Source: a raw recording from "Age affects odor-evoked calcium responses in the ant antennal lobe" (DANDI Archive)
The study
The authors image calcium in the antennal lobe of living clonal raider ants (Ooceraea biroi) given general odorants, alarm pheromones or paraffin oil solvent, and ask whether odour coding differs between nurse-like ants about two weeks old and forager-like ants about two months old.

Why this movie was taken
It is one of many recordings in that collection, not picked for what it shows. A 16-day-old clonal line B worker (ie1-DsRed, ObirOrco-QF2, 15xQUAS-GCaMP6s) gets 48% isopropanol, a general odorant, triggered from 2.4 to 7.4 s. GCaMP6s reports calcium in Orco-positive olfactory sensory axons in the glomeruli. Right antennal lobe; up is lateral, right is anterior, though the picture may be rotated or mirrored. Top row: mean of 4 planes 25-70 µm deep; bottom: 4 planes 85-130 µm deep. Left: fluorescence, contrast fixed per row. Right: dF/F against the first 3 volumes (dark grey none, brighter a rise, black a fall). 40 volumes, 1.21 s apart, 0 to 47.18 s; 0.385 µm per pixel. Planes are aligned in x and y only: depth motion can cause flicker or lobe-wide bright and dark mottling, and bleaching slow dimming. Glomeruli outside these planes are missed.

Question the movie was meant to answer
Does calcium in the glomeruli change around the isopropanol stimulus, and if so where, when and for how long?

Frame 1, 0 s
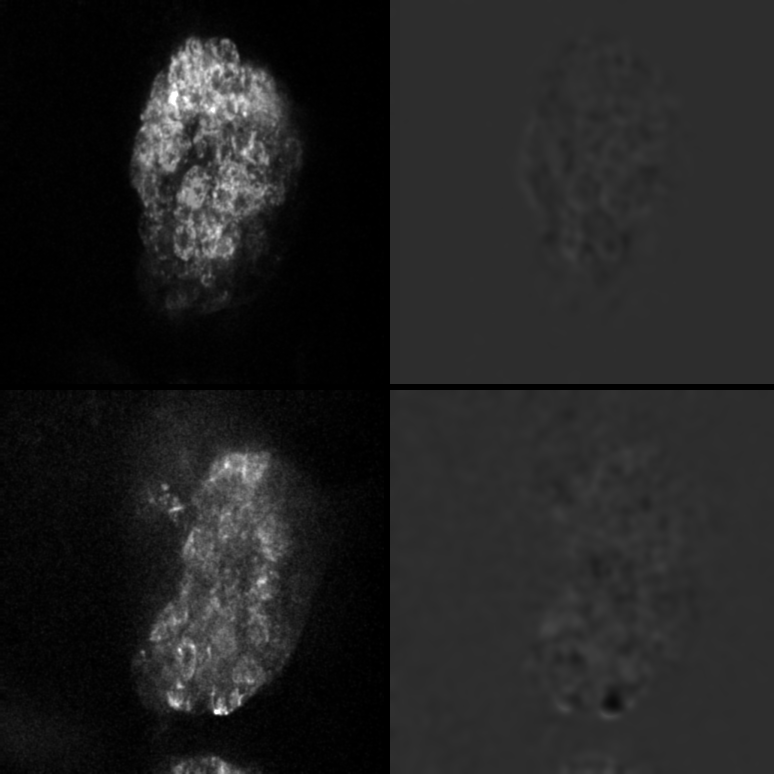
Olfactory sensory neurons in the ant's antenna send their axons into this antennal lobe, where they end in glomeruli, compact knots of synapses. Ants have hundreds of glomeruli, and each is thought to collect axons from neurons sharing one odorant receptor, which works with the co-receptor Orco. Odour binding depolarises the neuron, spikes reach its terminals and calcium enters to drive transmitter release onto projection neurons and local interneurons. GCaMP6s reports only that sensory input, and its slow decay will outlast the spiking. The experiment asks which glomeruli isopropanol recruits, and for how long.

The lobe is now at rest, 2.4 s before the trigger. Resting GCaMP6s outlines packed glomeruli in the superficial planes, many with bright rims and dimmer centres, as expected if sensory axons end mainly in the outer layer, as in other Hymenoptera. Deeper glomeruli look less distinct, partly because tissue scatters light. Across the lobe dF/F is nearly flat, with one exception: a small deep patch at the medial edge is darker than its baseline. Because that baseline averages this volume with the next two, the last at about trigger time, calcium there may soon rise spontaneously or at odour onset; slight movement of the bright axons beside it could also explain it.

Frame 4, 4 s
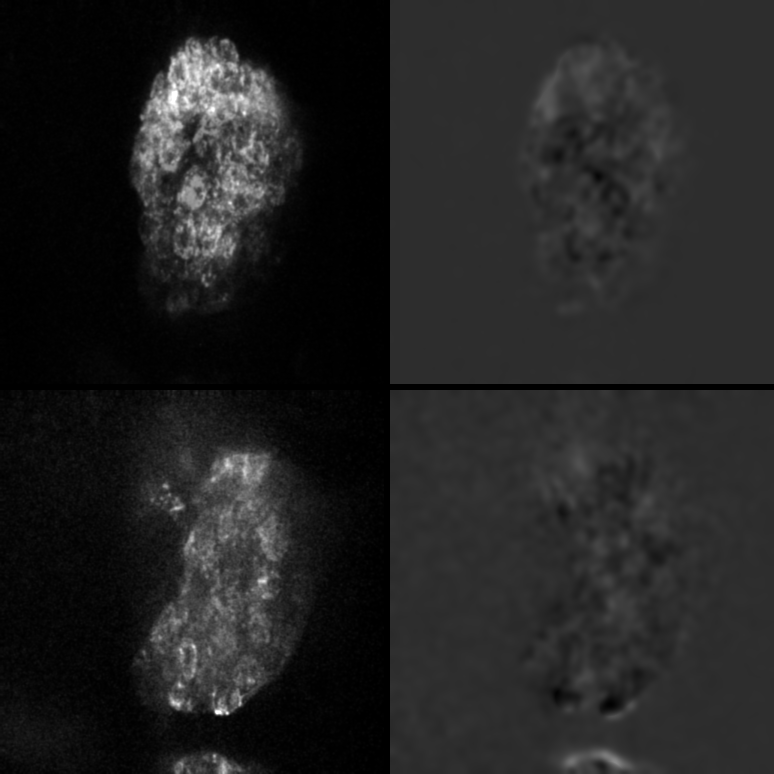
The first calcium rise may be starting in superficial sensory axons, about 1.2 s after the trigger, while the deep terminals are still at baseline on average. Patches at the posterolateral margin, the lateral end and the anterior edge stand roughly 10 to 18% above baseline, well beyond the few per cent of flicker in the preceding volumes. A single volume cannot make this secure, because the lobe has probably also shifted slightly in depth: the superficial centre darkens and the deep planes become mottled without a net gain. Planes within a volume are also scanned at different moments, so a superficial lead need not mean that those neurons fired first.

Beyond the medial edge, the neighbouring structure, probably the opposite antennal lobe, gains a bright rim over a darker interior after dimming in the volume before. That fits movement relative to the aligned lobe at least as well as axonal calcium entry. The ant may have moved its brain by contracting muscle or pumping haemolymph. Odour may also still be reaching the antenna, so the persistence of the superficial patches will matter. The deep medial patch I flagged is dark again after the trigger, which argues against an odour-onset rise there and favours movement of bright axons.

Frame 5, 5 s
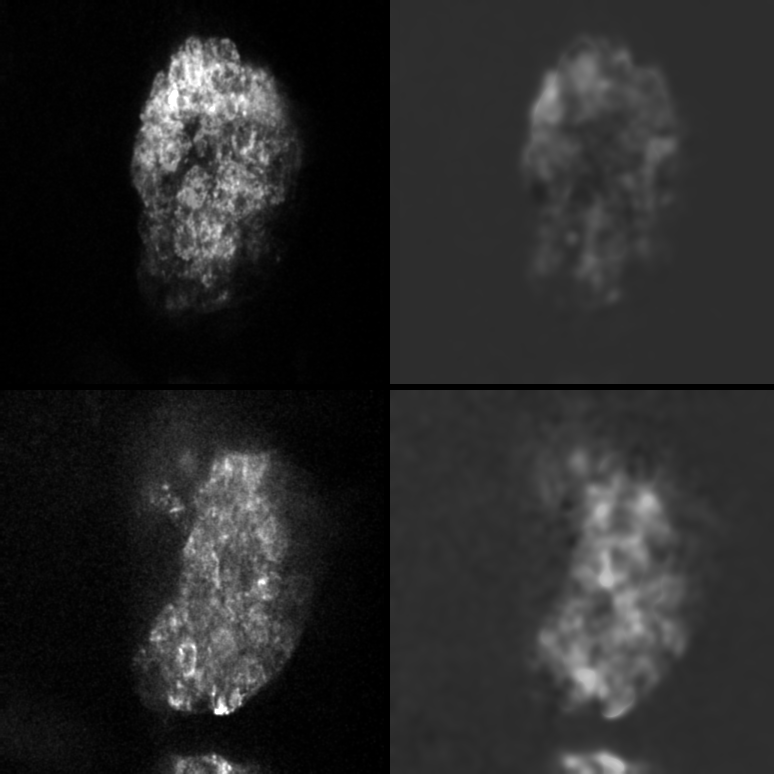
Sensory axons across much of the lobe are now taking up calcium, about 2.4 s after the trigger, probably in answer to isopropanol. Deep dF/F rises from mottled to almost uniformly positive within one volume, averaging about 24%, with stronger foci near the medial edge, mid-lobe and toward the lateral end. In the superficial planes the rise is smaller and patchier, averaging about 11%: strongest along the posterolateral margin, then at the lateral end, weaker at the anterior edge and in medial patches, and near baseline in the centre. Concentrated isopropanol may drive many receptor types at once, each to a different degree.

A depth shift should swap bright for dark, yet both depths gain with almost no loss, which favours calcium. The superficial patches that were faintly raised in the last volume are the ones that strengthen, so that diffuse rise was probably early sensory input. The neighbouring lobe also brightens through its interior, as expected if both antennae smell the odour. Movement still contributes, though: the deep medial patches flipped from dark to bright beside strongly labelled axons, so single foci are not yet secure as glomeruli.

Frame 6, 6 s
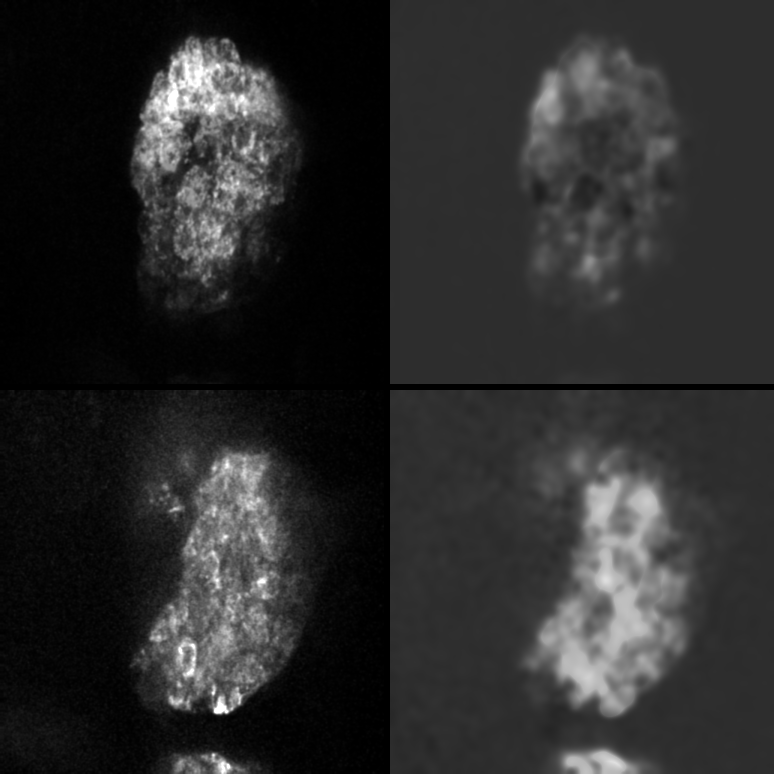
Calcium keeps building in the deep sensory axons about 3.6 s after the trigger, with isopropanol still on. Deep dF/F climbs to about 37% on average, and the foci from the last volume, two near the lateral end, one mid-lobe and one posteromedial, grow in place and merge into a nearly continuous network. That repeatability makes them more credible as active terminals. Rounded gaps between them rise only weakly, to roughly 20 to 30% against 75 to 85% beside them, and may be glomeruli whose receptors respond poorly, or axon-poor cores.

Superficial input also grows, but less: the lobe-wide average edges up to about 14%, the posterolateral and lateral patches strengthen, and a medial patch roughly doubles. Spots in the centre and on the posterior edge dip only slightly below baseline, too little to separate inhibition of sensory terminals from displacement. Deep fluorescence itself rises by about half, in step with dF/F, and the tissue's structure changes little, so axonal calcium rather than a depth shift carries most of the signal.

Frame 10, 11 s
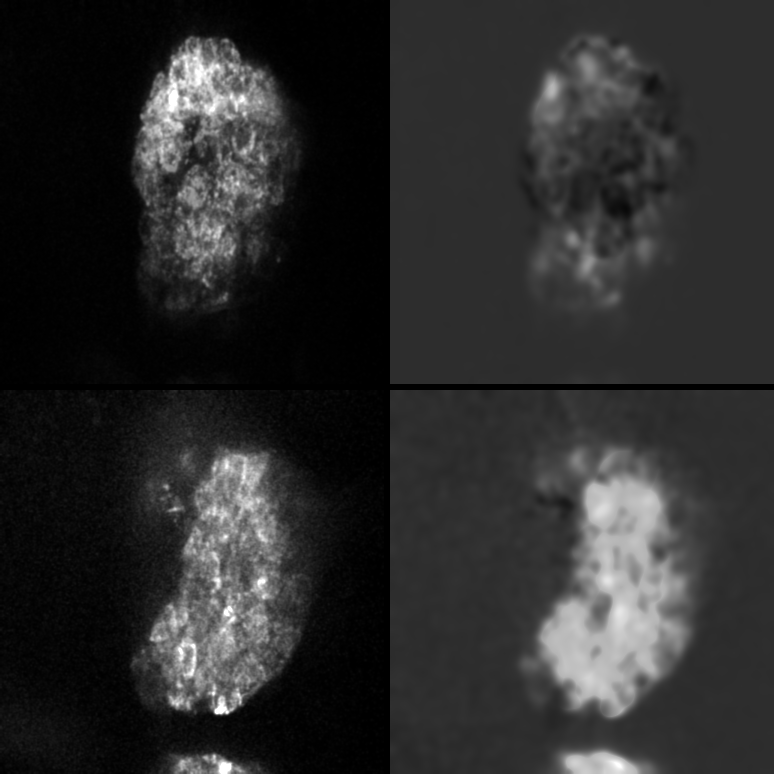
The deep sensory terminals carry on past the end of isopropanol delivery: their calcium signal climbs to about 46% above baseline by 8 s, then stays high, with a slight one-volume dip, through 11 s, some 3.6 s after the trigger closed. GCaMP6s decay should contribute, but so little decline suggests the neurons are still firing. In flies, intense odour also keeps sensory neurons firing past the pulse, and lingering odour and intracellular cascades both remain possible causes (PMC4994068).

Recruitment also spreads locally. The gap between the two lateral foci largely fills in, perhaps as weaker inputs add up, whereas the mid-lobe gap rises to only about 30%, roughly a third of its neighbours, making a weakly responding glomerulus or axon-poor core more plausible there.

Superficial input behaves differently: its broad rise peaks near 7 s at about 16% and halves by 11 s, while the deep signal holds. The posterolateral focus, lateral end and medial patches stay raised, but the centre and anterolateral edge slip slightly below baseline. Weaker drive, presynaptic inhibition or a depth shift could each shorten it. Displacement looks likely for the isolated axon cluster beside the deep lobe, where a dark patch forms beside a bright one.

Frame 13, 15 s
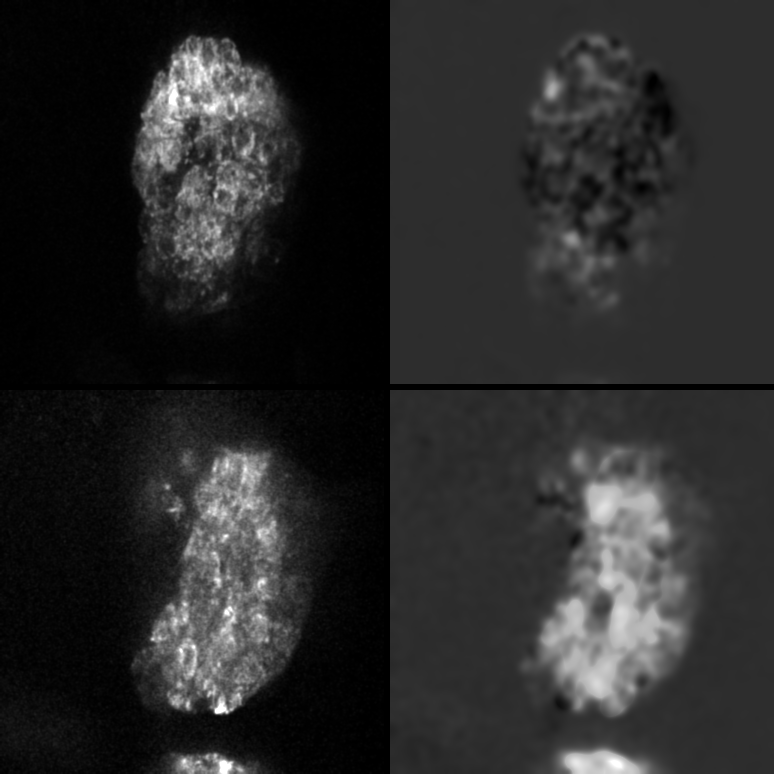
The deep sensory terminals have begun to recover: from 11 to 15 s, about 7 s after the trigger closed, their calcium signal falls steadily, from about 46 to 38%, and is still well above baseline. Weakly driven regions drop first. The gap between the two lateral foci reopens and the continuous posteromedial mass breaks up, while the posterolateral focus, the mid-lobe strand and a medial focus stay strong. These foci probably hold the axons isopropanol drives best, either because they started higher or because their receptors respond longer to residual odour. Slow GCaMP6s decay contributes, so the tail does not by itself prove continued firing. The neighbouring lobe remains bright.

The broad superficial response ends in this interval: its average returns to about baseline, leaving a shrinking posterolateral focus, medial patches that stay raised and a fading lateral rise. The anterolateral edge and scattered spots fall 10 to 20% below baseline. Uniform bleaching would not be this patchy. Some superficial glomerular outlines also change, so a lasting depth shift fits at least as well as presynaptic inhibition, and it could also explain new dark spots along the deep lobe's margins.

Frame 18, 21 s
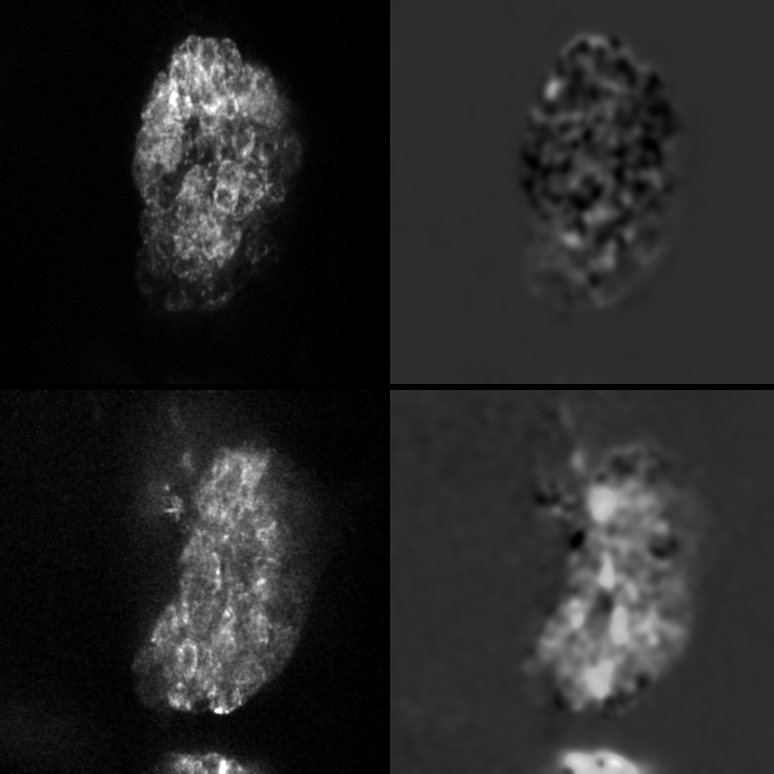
The deep sensory terminals keep recovering, and the broad response is resolving into a few persistent foci. Calcium falls gradually across most of the deep lobe, while posterolateral, mid-lobe and medial foci, plus one on each side of the weakly responding gap, stay clearly raised in fixed positions about 13 s after the trigger closed. The mid-lobe strand separates into two foci, so it probably included more than one glomerulus. Such a long tail probably outlasts GCaMP6s decay alone, and suggests that sensitive receptors still detect residual isopropanol or that their neurons fire on after it; slow calcium clearance could add to it. The neighbouring lobe also stays bright, consistent with a shared cause such as lingering odour.

Superficially, most of the medial rise fades, leaving the posterolateral focus and one bright medial spot. Elsewhere fine bright and dark mottling sharpens, and a faint crescent appears beside a dark patch in the centre as glomerular outlines change. The deep lateral tip and edge spots darken. Displacement now explains most of these falls better than inhibition does, and it may also hold up the medial spot.

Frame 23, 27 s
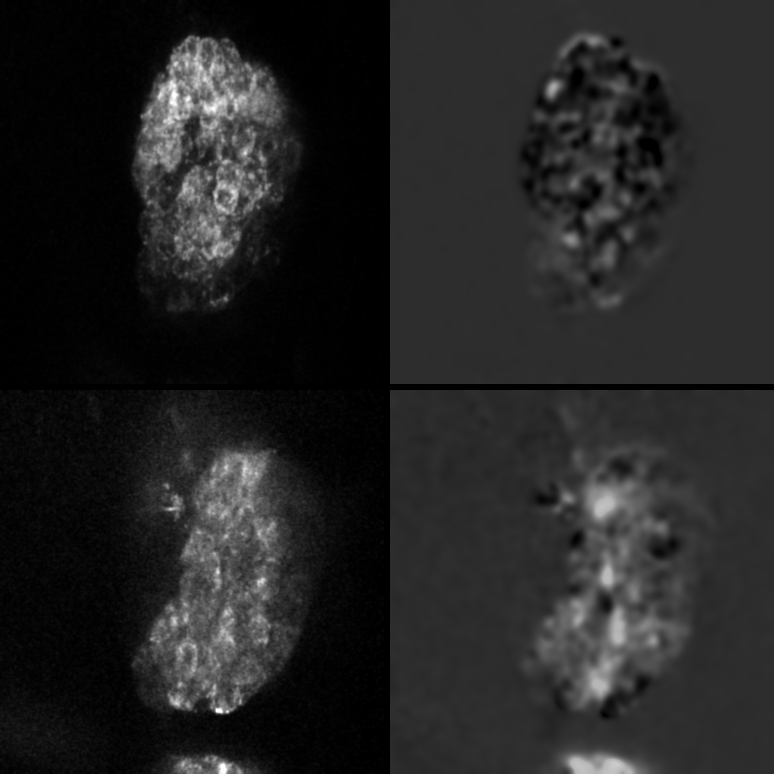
The deep sensory terminals are still recovering, slowly and without new recruitment, about 19 s after the trigger closed. Calcium between the foci drifts back toward baseline, most clearly in the anterior part of the lobe, while the posterolateral, mid-lobe and medial foci fade and shrink in place. That is what declining activity in fixed groups of axons should look like, whereas movement would more readily shift or flip them. The weaker focus on the posterior side of the weakly responding gap is now sinking into its surroundings, but its anterior counterpart remains distinct. The neighbouring lobe dims a little as well, so both lobes probably share a fading odour drive. Since strong foci simply take longer to reach baseline, their survival need not mean longer firing.

Superficial axons show no new response: the posterolateral focus weakens and the mottling persists. One central glomerulus gains a sharper rim, and dark spots grow along the deep anteromedial margin, so residual depth drift probably continues beneath the decay.

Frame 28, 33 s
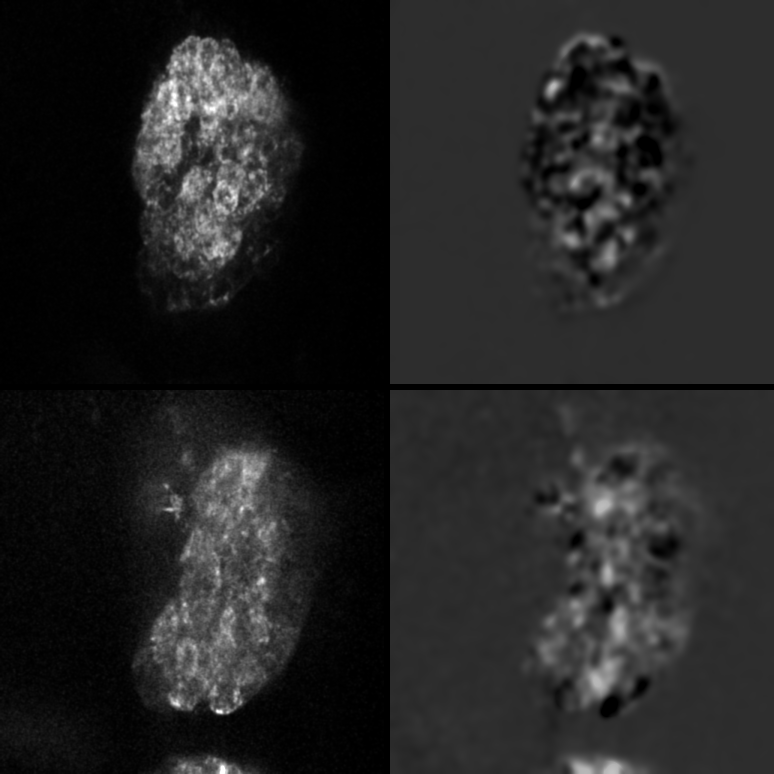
The deep sensory terminals continue their slow recovery, about 25 s after the trigger closed, but a further displacement at 28 s now overlies it and does not reverse. At that step the deep mottling sharpens, and the spots on the anteromedial edge deepen into two strongly dark patches beside a medial focus that briefly enlarges. In the superficial centre, the faint crescent that had been building beside its dark patch brightens, and both then persist through 33 s. Paired gains and losses at both depths, with changed glomerular outlines, fit a depth shift better than new axonal calcium entry, so I do not read the medial enlargement as renewed firing.

Beneath that step, the posterolateral and mid-lobe foci fade in place, and by 33 s the medial focus dims too. The neighbouring lobe loses its even brightness and becomes patchy, consistent with odour drive waning on both sides. Calcium in the strongest deep foci remains above the apparent baseline, but with signals this weak, displacement makes the exact end of the response hard to judge. Superficial axons show no convincing new response.

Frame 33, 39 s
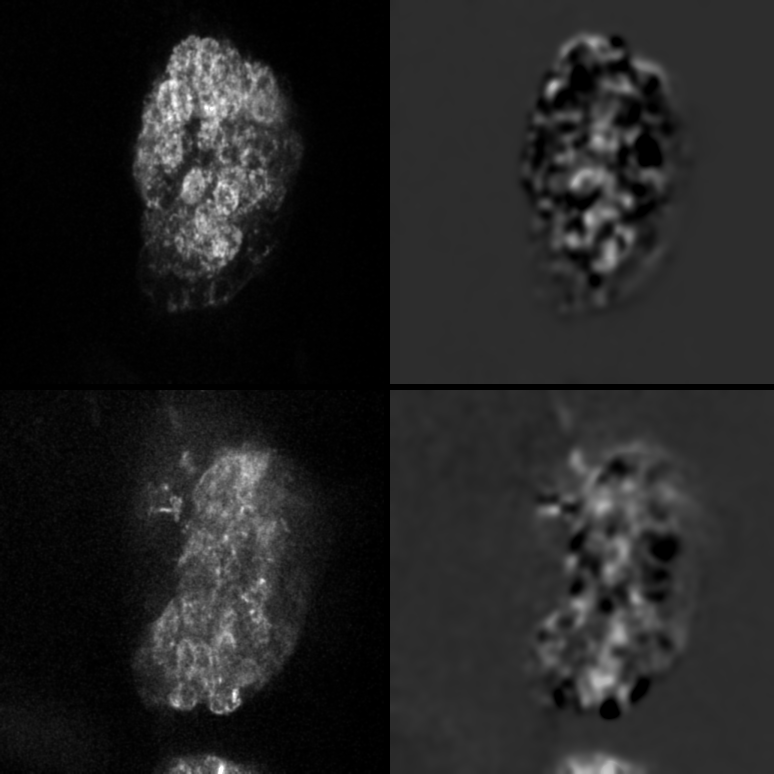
The deep sensory terminals keep losing calcium about 32 s after the trigger closed, but the signal is now small and tissue displacement shapes most of the map. The posterolateral and mid-lobe foci dim further in place, the mid-lobe one by about a third, while the medial focus does not fall at all and lies among dark edge spots, so its residual calcium is the least secure. The neighbouring lobe remains above baseline, which could reflect faint shared odour drive or its own displacement.

The isolated axon cluster beside the deep lobe changes shape, and a spot lateral to it brightens, fades and brightens again. The dark anterior patch enlarges overall and tends to grow and shrink with that spot, which points to small depth movements on top of a steady drift, probably muscular or haemolymph-driven, rather than axonal firing or inhibition. Superficially, the crescent persists beside its dark patch as two central glomeruli show clearer outlines, so the tissue has stayed displaced. No new glomerulus is convincingly recruited.

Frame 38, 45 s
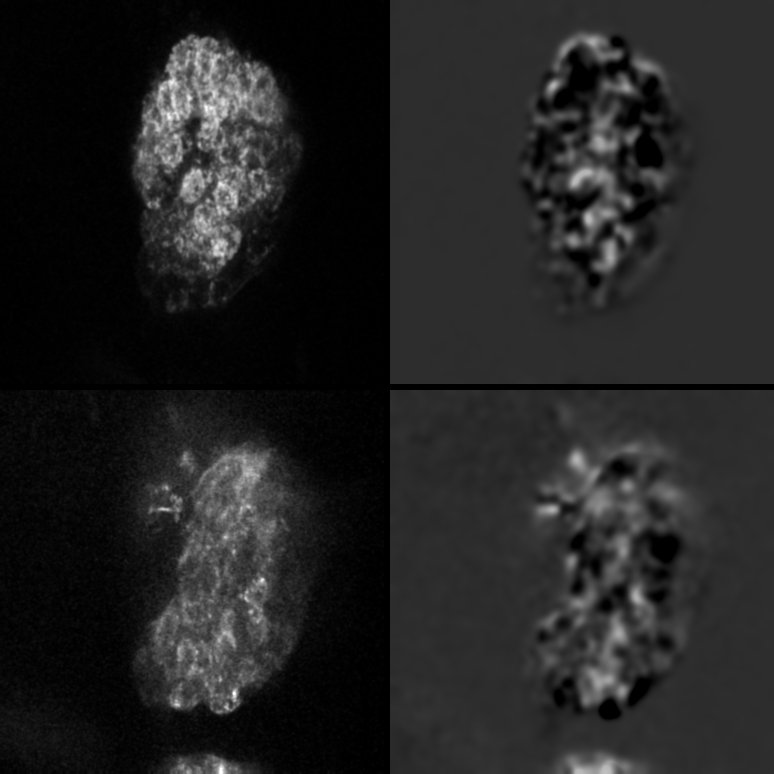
The deep sensory terminals are still recovering about 38 s after the trigger closed, although displacement hides part of it. The posterolateral focus loses about a quarter of its remaining rise over 6 s, the mid-lobe focus about half, and the strand lateral to the medial focus fades slightly. The deep lobe's average excess keeps to the decay it has followed since about 13 s, roughly halving every 11 s. Fixed foci that go on sinking at different rates fit a dying calcium transient better than a static offset, so very slow clearance or faint residual firing probably continues. The medial focus, which held level before, declines only modestly, so an offset from shifted tissue probably supports much of what remains there.

Depth movement goes on beside the decay. The spot lateral to the isolated axon cluster dims and then brightens again, while the dark anterior patch holds and then enlarges. A small anterior glomerulus gains a clearer rim as its dF/F creeps up, which fits axons moving into the sampled planes better than new recruitment. Superficial axons keep the same crescent and mottling.

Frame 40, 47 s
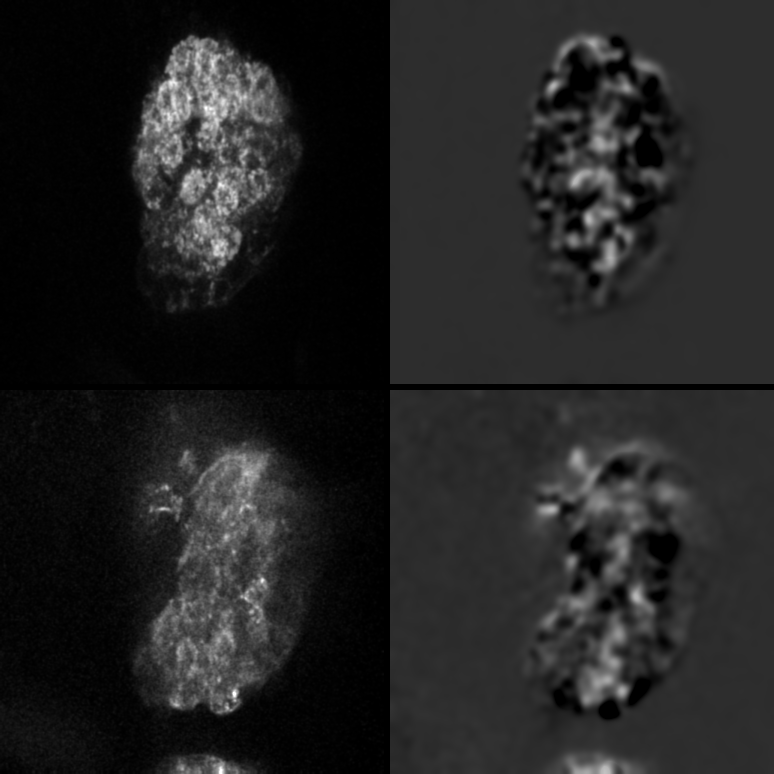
The sensory terminals show no new activity as the recording ends, about 40 s after the trigger closed, and two volumes are too few to show further recovery. The deep medial focus, the strand lateral to it and the dark edge patches hold their places, with changes little larger than the flicker between volumes, and the superficial crescent and mottling persist. A residual deep rise of several per cent remains, part calcium still clearing and part tissue offset, and bleaching would make it look smaller than it is. The neighbouring lobe also stays above baseline, so full recovery was not demonstrated.

Overall, isopropanol probably drove a broad deep calcium rise that was clear by about 5 s, peaked around 8 to 11 s and then faded over tens of seconds into a few foci. Superficial axons gave a weaker and briefer rise, strongest posterolaterally but also lateral, anterior and medial, which peaked near 7 s and was over on average by about 15 s. Without a solvent trial, airflow cannot be formally excluded, and movement certainly shaped the later map.

